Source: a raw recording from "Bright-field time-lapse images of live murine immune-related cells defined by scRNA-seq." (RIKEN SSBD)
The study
The depositors filmed single live mouse cells in bright field, then isolated each with an automated cell picker and profiled it by single-cell RNA sequencing, which gave its type. One set covers three cell lines (T cell, leukemia, hematopoietic progenitor); the other covers primary blood CD4+ T, CD8+ T and B cells.

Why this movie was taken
It is one of many recordings in a collection pairing a live cell's appearance with its sequenced type. This cell was typed as the hematopoietic progenitor line; the three lines were imaged as a mixture (inferred from the file name). Greyscale transmitted light, Nikon Ti2-E inverted microscope, 20x objective, one focal plane. Brightness is optical contrast and depends on focus; there is no reporter. 30 frames, 1 min apart, 0 to 29 min. The field is a 32 x 32 µm crop, enlarged 4x from 100 x 100 px (0.08 µm per pixel as shown), with one fixed contrast and no frames dropped or averaged. The crop appears re-centred on the cell in each frame (inferred), so travel across the dish cannot be read. No treatment, stimulus or control is recorded; medium, temperature and substrate are unknown.

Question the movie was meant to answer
What do the outline, size and internal bright-field texture of this cell look like over 29 min, and do they change? The recording was not selected for any event and may be uneventful.

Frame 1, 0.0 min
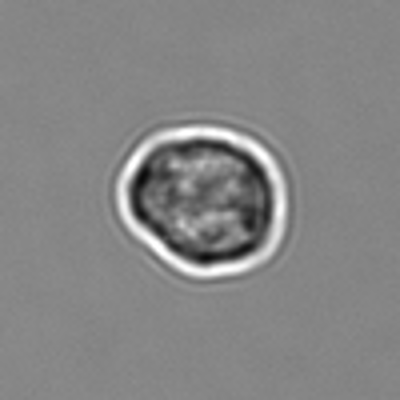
This is a single mouse hematopoietic progenitor cell, from a blood precursor line. Which line is not recorded, but such lines can grow in suspension while keeping the capacity to mature, as EML cells do [PMC3297581]. Cells of this kind typically have a large nucleus, a thin layer of cytoplasm rich in ribosomes, and an actomyosin cortex under the membrane. Cortical tension pulls such a cell toward a sphere, while local actin assembly or cortical weakening can push out ruffles, blebs or a leading edge. The recording asks how much shape, size and internal texture vary over 29 min in a cell with no recorded treatment, whose type was then read from its RNA.

At the start the cell is intact and mildly elongated, about 14 by 12 µm at the outside of the bright rim and 11.5 by 10 µm at its inside. It is not a perfect sphere: one flank is flattened, even slightly indented, and the opposite side is broadly curved, so cortical tension is probably uneven around the cell. No bleb, thin protrusion or division furrow is visible. The mottled interior fits a cell full of organelles, but without a label the nucleus cannot be separated from cytoplasm, and the grain depends partly on focus. The continuous, refractile edge suggests an intact membrane and a living cell, though one frame cannot show activity.

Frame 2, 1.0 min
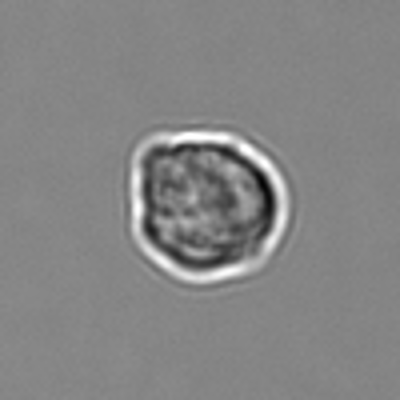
The progenitor is reshaping its surface within a minute, so its cortex is probably being actively remodelled rather than holding a fixed shape. The cell has become more angular: two blunt corners have formed on nearly opposite sides, with a straight, slightly notched flank beside one of them, and the longest dimension, still just under 14 µm, now runs between the corners, about 25° from the old axis. At both corners the refractile edge is weaker, which would fit thin or organelle-poor cytoplasm, as in a low ruffle or a shallow bleb. Local actin assembly or a weakened patch of cortex could produce either, and one-minute sampling cannot separate them.

The interior mottling has also rearranged, with no feature clearly traceable from the first frame. Organelles may have moved, but a loosely held cell could also have turned or rolled, carrying the old indentation round to the notched flank; a small focus shift could add to this. The projected area is only 2 to 3% smaller, too little to suggest a loss of volume.

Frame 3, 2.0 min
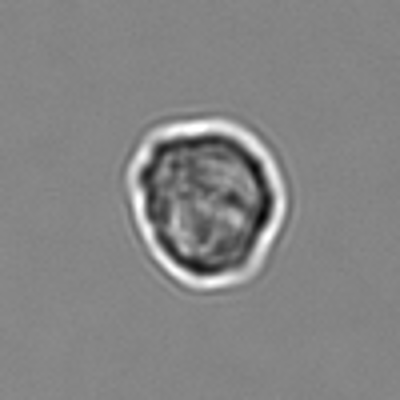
The progenitor keeps reshaping locally, and its two corners now behave differently, which fits a cortex whose tension and actin assembly are controlled patch by patch. One corner has broken up: its broad shoulder has flattened, leaving a smaller bump along the flank with a shallow notch beside it. The opposite corner remains, its refractile edge still weak, and the flank leading to it has become slightly concave. A low ruffle or shallow bleb that lasts at least a minute could explain that corner, but neither can be confirmed. Simple in-plane rotation does not account for the loss of one corner; rolling out of plane remains possible.

The cell now spans about 1.3 µm more in one direction with little change across it, and its projected area has risen by about 4%, so it may have flattened slightly; a change in volume cannot be read from one plane. The interior has rearranged again into streaks and patches that cannot be securely matched to organelles. No furrow has formed.

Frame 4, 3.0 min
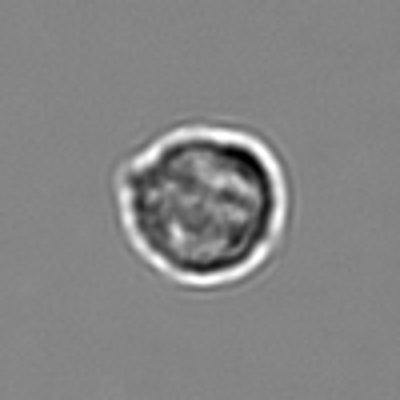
The progenitor has concentrated its protrusion at one site while rounding elsewhere, as expected if cortical tension smooths most of the surface and a local patch yields or assembles actin. The small bump left from the broken-up corner has pushed out by nearly 1 µm into a blunt point, with a weak refractile edge at its tip and a straight flank beside it. The opposite corner, which had persisted, has withdrawn, and its concave flank has filled out into a curve. Retraction there could have pushed cytoplasm toward the growing point, but bleb-like flow and actin-driven extension still look alike.

The cell is about 1 µm shorter along its former long axis but wider across the new point, so this looks like redistribution rather than clear shrinkage. A dark patch and its pale neighbour keep roughly their positions, making a large roll less likely, although the texture around them has changed.

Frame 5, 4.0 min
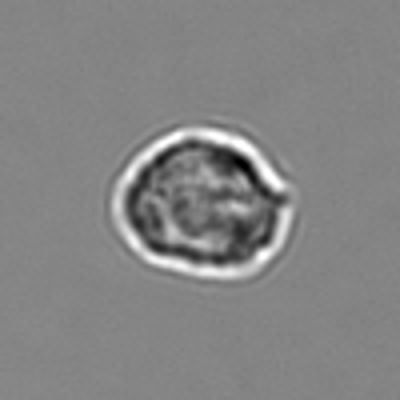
The progenitor has switched its main protrusion to the far side of the cell within a minute, so neither site is yet behaving as a stable leading edge. The blunt point of 3 min has merged into a broad curve, partly because the flank beside it has filled out, while a new narrow point has emerged roughly opposite. Several dark and pale patches inside stay close to their earlier positions, so rolling is unlikely to have carried the old point across.

The flank leading to the new point has straightened and become slightly concave, and the cell's underside in this view has flattened. A taut cortex drawing in there could drive cytoplasm outward, though the narrow, angular tip fits a small actin-supported ruffle at least as well as a smooth bleb. The cell is about 1 µm longer and somewhat narrower, consistent with redistribution of its contents rather than clear growth. No division furrow is visible.

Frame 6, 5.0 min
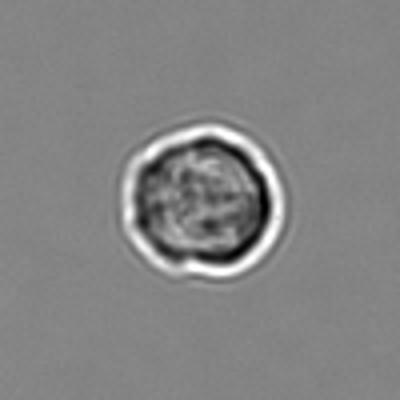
The progenitor has pulled in its narrow point within a minute and rounded up, as expected when cortical tension overcomes a protrusion that is not anchored or continually rebuilt. Where the point stood, the edge is now a smooth, continuous curve, so this was a brief extension rather than a leading edge. That lifetime would suit a short-lived actin ruffle or a retracting bleb.

The cell is about 1.5 µm shorter along its former long axis and hardly wider across it, so its projected area has fallen by about 6%. Unlike the earlier shifts, this is not explained by redistribution within the plane. The cell has probably become taller as it rounded, though its height is not visible and water loss cannot be excluded.

Rounding is incomplete: the underside has a new small notch beside a faint-edged bump, and the far flank has shallow angles, so the cortex remains uneven. The notch is one-sided, unlike a division furrow. The interior mottling has rearranged too much to trace organelles.

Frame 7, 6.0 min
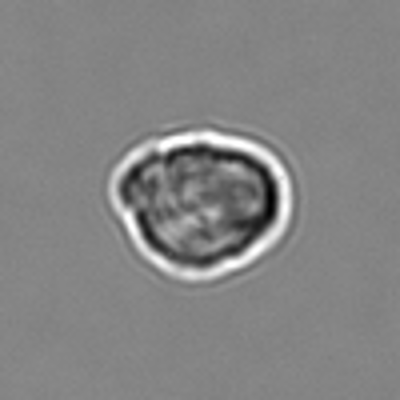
The progenitor has pushed out a broad lobe, probably because cytoplasm flowed into a patch where the cortex was weaker or actin was assembling. The lobe is about 5 µm wide at its base, and the refractile edge steps abruptly at both shoulders. Two shallow angles with a fainter edge between them already marked roughly this flank at 5 min, so the patch may have been set apart before it bulged.

The rounded front and sharp shoulders would suit a large bleb, but the mottling inside shows that the lobe is not a clear, newly filled one. A blunt actin-driven pseudopod remains possible.

The cell is nearly 2 µm longer, with little change in width, and its projected area has fully recovered to its 4 min value. That favours reversible flattening and rounding over lasting water loss at 5 min. The underside notch has smoothed away, consistent with a passing cortical dent. The lobe's neck is shallow and off-centre, unlike a division furrow, and one frame cannot establish lasting polarity.

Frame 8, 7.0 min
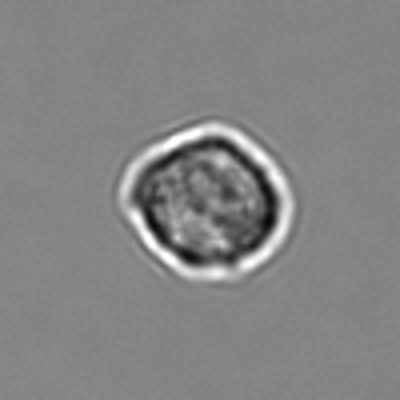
The progenitor is drawing in its broad lobe after about a minute, probably as contractile cortex reforms beneath that patch and returns cytoplasm to the cell body. One shoulder has smoothed into a nearly straight flank, while the other still shows a step beside a fainter edge, so retraction is uneven and incomplete. A bleb regaining its cortex would behave this way, but so would a failing actin-driven pseudopod.

The cell is nearly 1 µm shorter along the lobe's axis and up to about 0.5 µm wider across it. Its projected area is 3 to 5% smaller, so most of the change fits cytoplasm being redistributed, with perhaps a small gain in height. Some may have moved toward a new blunt corner, which rises near a slight bump already present at 6 min. Opposite it, the underside has a short flattened stretch with uneven edges, probably another local difference in the cortex. The lobe has therefore not become a lasting front, and no furrow has formed. The interior has again rearranged beyond tracing.

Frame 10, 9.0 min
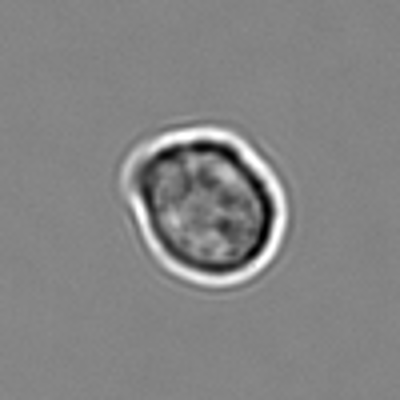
The progenitor is holding one protrusive side while a second lobe comes and goes opposite it, probably as its contractile cortex yields in another patch and cytoplasm is squeezed between them. By 8 min it had lengthened by about 1 µm and narrowed, as a blunt lobe with a faint-edged tip and one sharp shoulder pushed out opposite the remnant of the 6 min lobe, which still bulged by about as much. By 9 min the new lobe has rounded back into the cell body, and a bulge about 4 µm wide stands between two abrupt shoulders on the side that carried the earlier lobe.

This side has therefore bulged in every frame since 6 min, so it may be a persistently weak or actin-rich patch, though cell rolling could mimic a shared site. Optics make edges on this side about a fifth fainter, but at the 9 min bulge the edge is fainter than that explains, as thin cytoplasm would make it. Bulging within minutes resembles blebbing, but small pseudopods remain possible.

The 7 min corner has broadened into a curve and the flattened underside has filled out, so both were transient. The opposing lengthening and narrowing fits redistribution of cell contents. The shoulders are not a paired division furrow.

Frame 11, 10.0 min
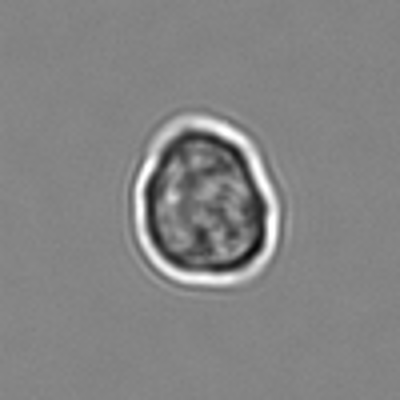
The progenitor has probably turned in the plane of view by about 30 to 50°, carrying its weak or actin-rich patch around with it. Both shoulders of the faint-edged bulge and the slight concavity on another flank have shifted in the same sense. A bright spot and perhaps a dark patch inside moved similarly, though their identities are unlabelled and the match is not exact. A travelling wave of cortical weakness or actin assembly could also move the bulge, but would not so readily shift the interior with it. A loosely held cell could be turned by its own shape changes or by the medium.

The bulge has also blended into a tapered end, with one shoulder smoothed and the other still stepped, so cortex there was probably remodelled during the turn. The opposite end has flattened. Length, width and projected area are about the same once the axis has turned. Turning means that position in view alone cannot show which part of the cortex is protruding.

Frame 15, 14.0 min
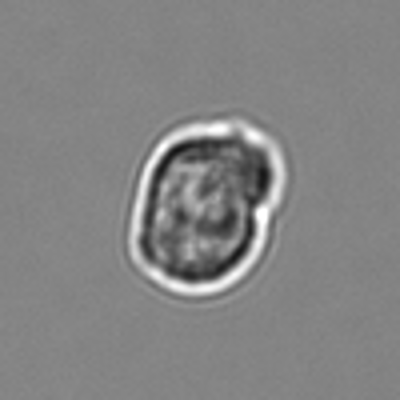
The progenitor has kept one protrusive end for several minutes and then enlarged it into a lobe, so its cortex may be becoming more polarised than the earlier brief bulges suggested. The tapered end persisted through 12 min with its shoulders changing, sharpened into a narrow corner by 13 min, and by 14 min has given way to a lobe about 6 to 7 µm wide, set off by a deep notch on one side and a small one on the other. Over these four minutes it moved about 60° further round in the sense of the 10 min turn. The fast final step and fairly even lobe interior fit cytoplasm bursting into a weak patch, as in a large bleb, though an actin-driven pseudopod remains possible. The projected area rose by about 8% at 13 min and stayed high, so the cell probably flattened as it protruded.

A small gap in the refractile edge appeared at the opposite end at 11 min, shifted around the cell, became a faint-edged bump by 13 min and has since merged into a blunt corner. It moved between 11 and 12 min while the tapered end barely did, so rigid rotation alone cannot explain both. This corner could be a contracting rear, but that is a guess. The unequal notches isolate a lobe, unlike a division furrow.

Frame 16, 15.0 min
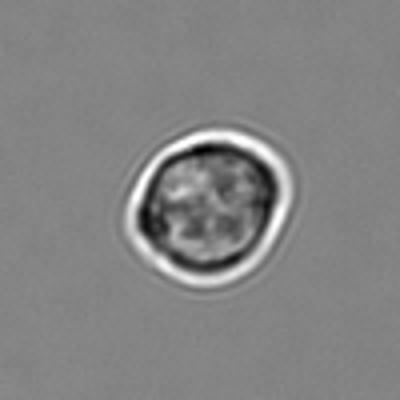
The progenitor has absorbed most of its large lobe within a minute, probably as contractile cortex rebuilt beneath it and cytoplasm spread back through the cell. Both bounding notches have disappeared, leaving a smooth shoulder with a slightly weak refractile edge beside a straight flank. Such fast recovery suits a retracting bleb, since blebs in other cells expand for 10 to 30 s and retract over 1 to 2 min [PMC4632591], though a collapsing actin-driven pseudopod is not excluded.

The cell is about 1.5 µm shorter along its former long axis, while its narrow axis has widened by only about 0.4 µm, so its projected area has fallen by about 6%, as much as at 5 min. Redistribution within the plane does not explain this; the cell has probably become taller, though water loss cannot be excluded. The loss of both notches also argues against a division furrow.

A blunt, weak-edged corner remains on the side away from the former lobe, shifted slightly around the outline, with dark material inside it and a shallow dent beside it. It could be a residual rear or the next yielding patch. The stronger polarity suggested at 14 min now looks less secure, because the enlarged lobe did not last. The interior has rearranged again, beyond reliable tracing.

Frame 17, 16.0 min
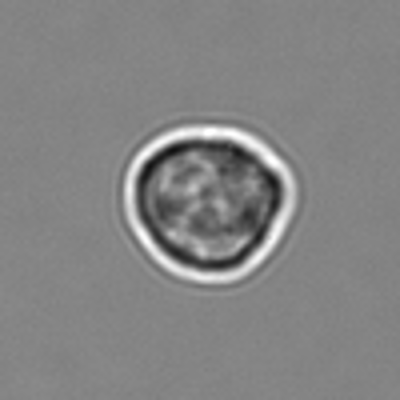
The progenitor has pushed out a small blunt corner where its large lobe was absorbed a minute earlier, so this patch probably stayed weak, or kept the ability to assemble actin, after the lobe retracted. The smooth shoulder left at 15 min now projects slightly, with a shallow notch on one side, a straight flank on the other and a weaker refractile edge at its tip. A renewed shallow bleb or a small ruffle would both fit.

On the opposite side, the weak-edged corner and its dent have rounded away and the dark material inside it has dispersed or left focus. That corner was therefore neither a lasting rear nor the next site to yield, as suggested at 15 min. Tension there could have pushed cytoplasm across the cell, but no flow is resolved. The interior pattern as a whole kept its orientation, which argues against in-plane rotation.

The cell has widened by about 1 µm across its former long axis with little change along it, and its projected area has risen by 6 to 7%, back to its 14 min value. It has probably flattened again, which favours a reversible change in height over lasting water loss at 15 min. The notch is one-sided, unlike a division furrow.

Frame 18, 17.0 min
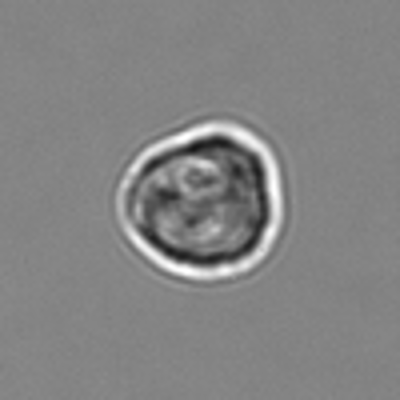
The progenitor has withdrawn the small corner that formed at 16 min and now bulges elsewhere, so that patch did not hold as a protrusive site. A nearly straight flank replaces the corner, while a blunt shoulder has risen about 60° away around the outline, beside a slightly concave stretch. On the side opposite the former corner, the cell has narrowed into a rounded end with a weak refractile edge. Cortical contraction at the old corner, with yielding or actin assembly at the other two sites, could produce this; a shallow bleb and a low ruffle remain alternatives.

The new shoulder resembles the old corner turned through the view, but a dark patch on the far side of the interior stays near its earlier place, making rigid rotation an incomplete explanation. A pale ring about 3 µm across is now clearer around a dark centre; it could be an organelle or nuclear feature coming into focus. Overall dimensions change little, with projected area about 3% smaller, so redistribution explains most of the change. No furrow has formed.

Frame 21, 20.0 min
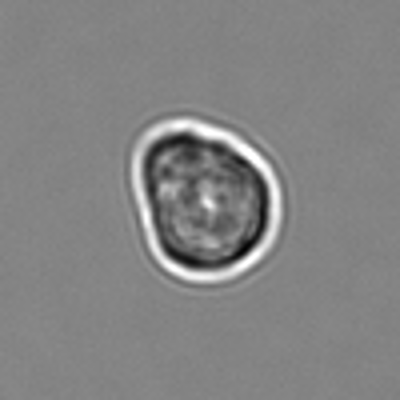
The progenitor has sustained one protrusion for about two minutes while its position shifted around the outline, so either the cell is turning or a wave of cortical weakness or actin assembly is travelling around it. By 18 min the tapered end had rounded up and a small faint-edged bump with a notch on one side had appeared on the flank below the 17 min shoulder. This became a blunt cone by 19 min and is now a broad lobe, displaced by about 40° and then 45°. Dark material near its base moved roughly the same way, and the interior as a whole best matches a smaller turn of about 30° per step, so partial rotation is likely but the match is weak. The notch now lies on the opposite side of the lobe, however, so cortex was also remodelled.

The cell is about 1 µm narrower across one axis, with its flank drawn straight beside the lobe, probably because contraction there pushed contents into it. The pale ring of 17 min had broken down to a short pale arc by 18 min, so it is not a dependable nuclear landmark. The one-sided notch is unlike a division furrow.

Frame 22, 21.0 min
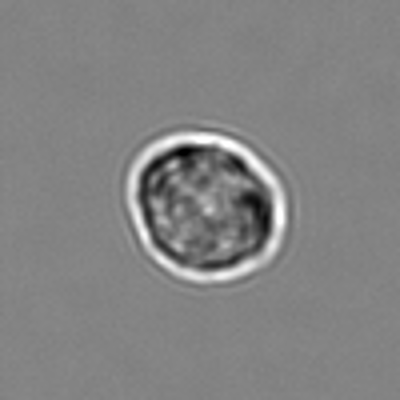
The progenitor has flattened its broad lobe into a smooth, blunt end within a minute, probably as contractile cortex rebuilt beneath the lobe and returned cytoplasm to the cell body. The bounding notch is nearly gone and the flank drawn straight at 20 min has filled out. The end still stands about 0.7 µm above the rest of the outline, down from 0.9 µm, and lies about 20° further round in the direction the lobe was already moving. The protrusion has therefore shrunk rather than clearly ended, and the cell has smoothed without rounding: it remains about 15% longer than wide. Its projected area is only about 2% smaller, so redistribution fits better than volume loss.

Roughly opposite the lobe, a low, weak-edged corner has appeared beside a dark, curved patch about 3 µm long. Retraction may have pressed cytoplasm into a yielding patch there, but a small actin ruffle is also possible. The dark patch could be crowded organelles, a surface fold or material entering focus. No division furrow is visible.

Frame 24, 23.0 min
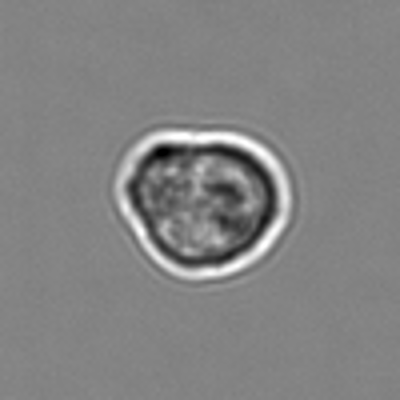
The progenitor is extending again on the side where its lobe had smoothed down at 21 min, so that region probably stayed weak or able to assemble actin. By 22 min a low, faint-edged bulge stood there with an abrupt step at one end, about 0.9 µm above the rest of the outline, and by 23 min it had become a broad, tapered end with a straight flank beside it. The weak corner opposite rounded away by 22 min, so it did not become the next protrusion.

Two dark patches inside stay near their 22 min positions as the end extends, which favours local cortical remodelling over a large roll. They remain unidentified, and the dark arc at the 21 min margin cannot be securely matched to them.

Between 22 and 23 min the cell lengthened by over 1 µm toward the new end without narrowing, and its projected area jumped by about 10%, from its lowest value so far. It has probably flattened, though its height is not visible and swelling cannot be excluded. A shallow notch beside the tapered end has no partner opposite, unlike a division furrow.

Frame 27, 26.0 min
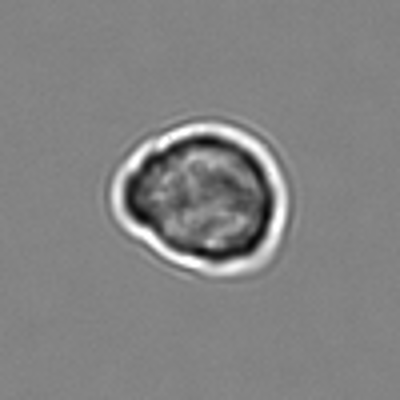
The progenitor has kept protruding at the same end for about four minutes, so that region may be acting as a temporary front rather than the site of a single brief bleb. By 24 min the end had become a broad, faint-edged lobe with an abrupt step on one side. By 25 min the step had smoothed and the lobe's edge had sharpened, perhaps as cytoplasm filled it and cortex rebuilt. It has now narrowed at its base, with a small step on one side and a broader concavity on the other, probably where the cortex is contracting or lagging behind. Repeated blebbing at one weak patch or a sustained actin-driven pseudopod would both fit.

Dark patches in the cell body stayed on the side away from the lobe through 25 min before fading, which argues against a large roll. A blunt corner formed there by 25 min and is now weak-edged, so it could be another yielding patch.

Overall length barely changed. The paired indentations are shallow, unequal and off-centre, so they mark a lobe's neck better than a division furrow.

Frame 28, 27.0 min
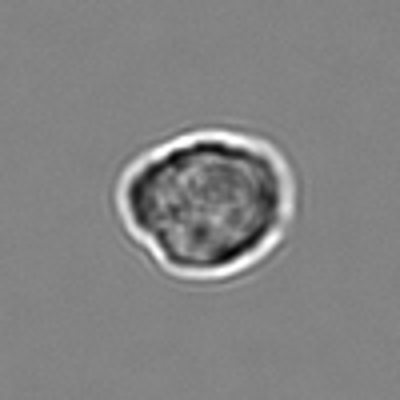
The progenitor now has a second yielding region opposite its persistent lobe, which makes the single temporary front suggested at 26 min less secure. A broad, weak-edged bulge about 5 to 6 µm wide has formed there, ending in an abrupt step. Beside it, the blunt corner of 26 min has been drawn into a straight flank, probably because cortex contracted there and pushed cytoplasm into the neighbouring patch. A shallow bleb would fit the sharp step, but a low actin ruffle remains possible.

The older lobe has blended partly into the cell body: its small step has smoothed away, while the concavity on its other side remains, more sharply angled. Because that concavity barely moved, rotation alone cannot have carried the weak corner to the new bulge. Length and width are little changed, favouring redistribution.

The interior has become finer-grained, with a dark spot about 1 µm across; organelles may have moved, but a focus change could also explain this. No division furrow is visible.

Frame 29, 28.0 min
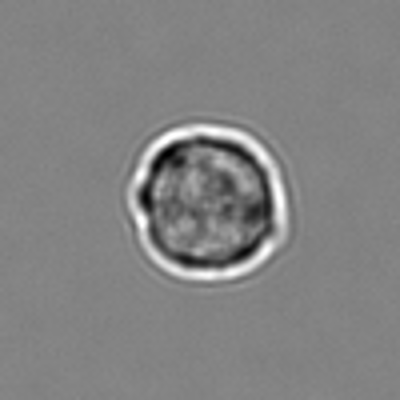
The progenitor has drawn in both opposing protrusions and rounded up within a minute, probably as cortical contraction outpaced the yielding of its two weak regions. Only a small nub about 3 µm wide, with dark material at its base, remains where the older lobe stood. It may be that lobe's last remnant or a new shallow bleb or ruffle. The lobe's lasting concavity has largely filled out, so the temporary front suggested at 26 min has not held its shape. The opposite bulge has shrunk to a weak-edged corner, and its step is still near the same place, which argues against a large in-plane turn.

The cell is about 1.5 µm shorter along the former lobe axis and about 0.7 µm wider across it. Its projected area is at most 2 to 3% smaller, so, unlike at 5 min, the contents of the lobes have mostly spread sideways into the cell body, with little sign of a change in height or volume. Interior patches are coarser and the 27 min dark spot cannot be traced, through organelle movement or focus. No division furrow is visible.

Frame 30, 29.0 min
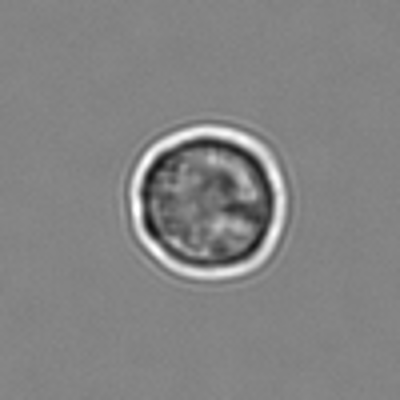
The progenitor has completed its rounding, probably because contractile cortex now spans both patches that had been yielding, so no side is left weak enough to bulge. The nub and the dark material at its base have been absorbed, and the weak-edged corner opposite has smoothed away with its step. The nub therefore did not grow into a new protrusion. The refractile edge is now nearly even, although a straighter flank and a shallow angle remain on the nub's side.

The cell is almost circular, about 12 to 12.5 µm across, and its projected area is about 2 to 4% smaller than at 28 min, so it may have gained a little height as the last protrusions went in. A dark spot and the pale arc beside it keep their places, and a dark patch near the former corner now reaches inward as a streak, so local smoothing explains the change better than a roll. Organelle movement or focus could account for the streak.

Over 29 min, this cell has cycled between protrusion and rounding, with projected area rising and falling by up to 10% in a minute but no lasting front, established volume change or division; whether blebs or actin-driven ruffles dominated remains unresolved.

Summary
This hematopoietic progenitor remodelled its surface throughout, probably through competition between cortical tension, which rounds the cell, and local weakening or actin assembly, which lets cytoplasm push out. Blunt corners formed and shifted from 1 to 4 min, before the cell rounded at 5 min. One side then bulged from 6 to 9 min while a lobe opposite it came and went, and the cell probably turned partly by 10 min. A tapered end moved slowly around the outline from 10 to 13 min, became a notched lobe at 14 min and was mostly absorbed by 15 min. After brief corners at 16 and 17 min, another protrusion moved the opposite way around the outline from 18 to 20 min, smoothed down without vanishing at 21 min, and extended again on nearly the same side from 22 to 27 min, joined by an opposing bulge at 27 min. Both withdrew at 28 min, leaving a nearly circular cell at 29 min. Some steps fit redistribution within the plane; others also changed projected area, probably through height. No lasting front or division appeared. Molecular activity was not visible.

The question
The movie answers clearly for outline and partly for size and texture. The outline changes repeatedly, from flattened on one flank (0 min) to lobed and notched (14 min), smooth but still elongated (21 min) and almost circular (29 min). The cell spans roughly 11 to 15 µm at the outer rim. Its projected area varies between about 117 and 134 µm²: it falls by about 6% at 5 and 15 min, rises by 6 to 10% at 6, 13, 16 and 23 min, and is lowest at 21 to 22 min. Height is unseen, so no volume change can be established. The mottled texture rearranges often, although a few patches keep their places between neighbouring frames. Rolling, focus and organelle movement cannot be fully separated, and the nucleus cannot be identified. One cell cannot show what is typical of this line, although a second progenitor in the collection also cycled between lobes and near-circular outlines.

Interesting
1. Protrusions tended to have weak refractile edges, even after allowing for one side of the field that images about a fifth fainter, and some shrank within a minute (14 to 15 min, and 27 to 28 min). Blebs elsewhere retract over 1 to 2 min [PMC4632591], so this could be blebbing; confidence is moderate for rapid retraction and low for mechanism. Membrane and F-actin labels, imaged every second, would show whether membrane expands before cortex forms; myosin or Arp2/3 inhibition would test the forces.

2. Near-round outlines (5, 16 to 17, 28 to 29 min) did not consistently come with a smaller projected area: it was low at 5 and 29 min but high at 16 min, and lowest at 21 to 22 min when the cell was elongated. Height and outline may therefore vary partly independently, rather than in single whole-cell contractile pulses; this is a guess. A myosin reporter with three-dimensional volume imaging, over hours, would separate height gain from water loss.

3. The protrusive side moved around the outline one way (9 to 16 min) and later the other way (18 to 23 min), then stayed near one site (23 to 27 min). The interior often seemed to turn the same way, by less, so slow cell rotation and travelling cortical activity may both contribute; confidence is low. Surface-bound beads and a nuclear dye would track rotation while an actin reporter follows the cortex.

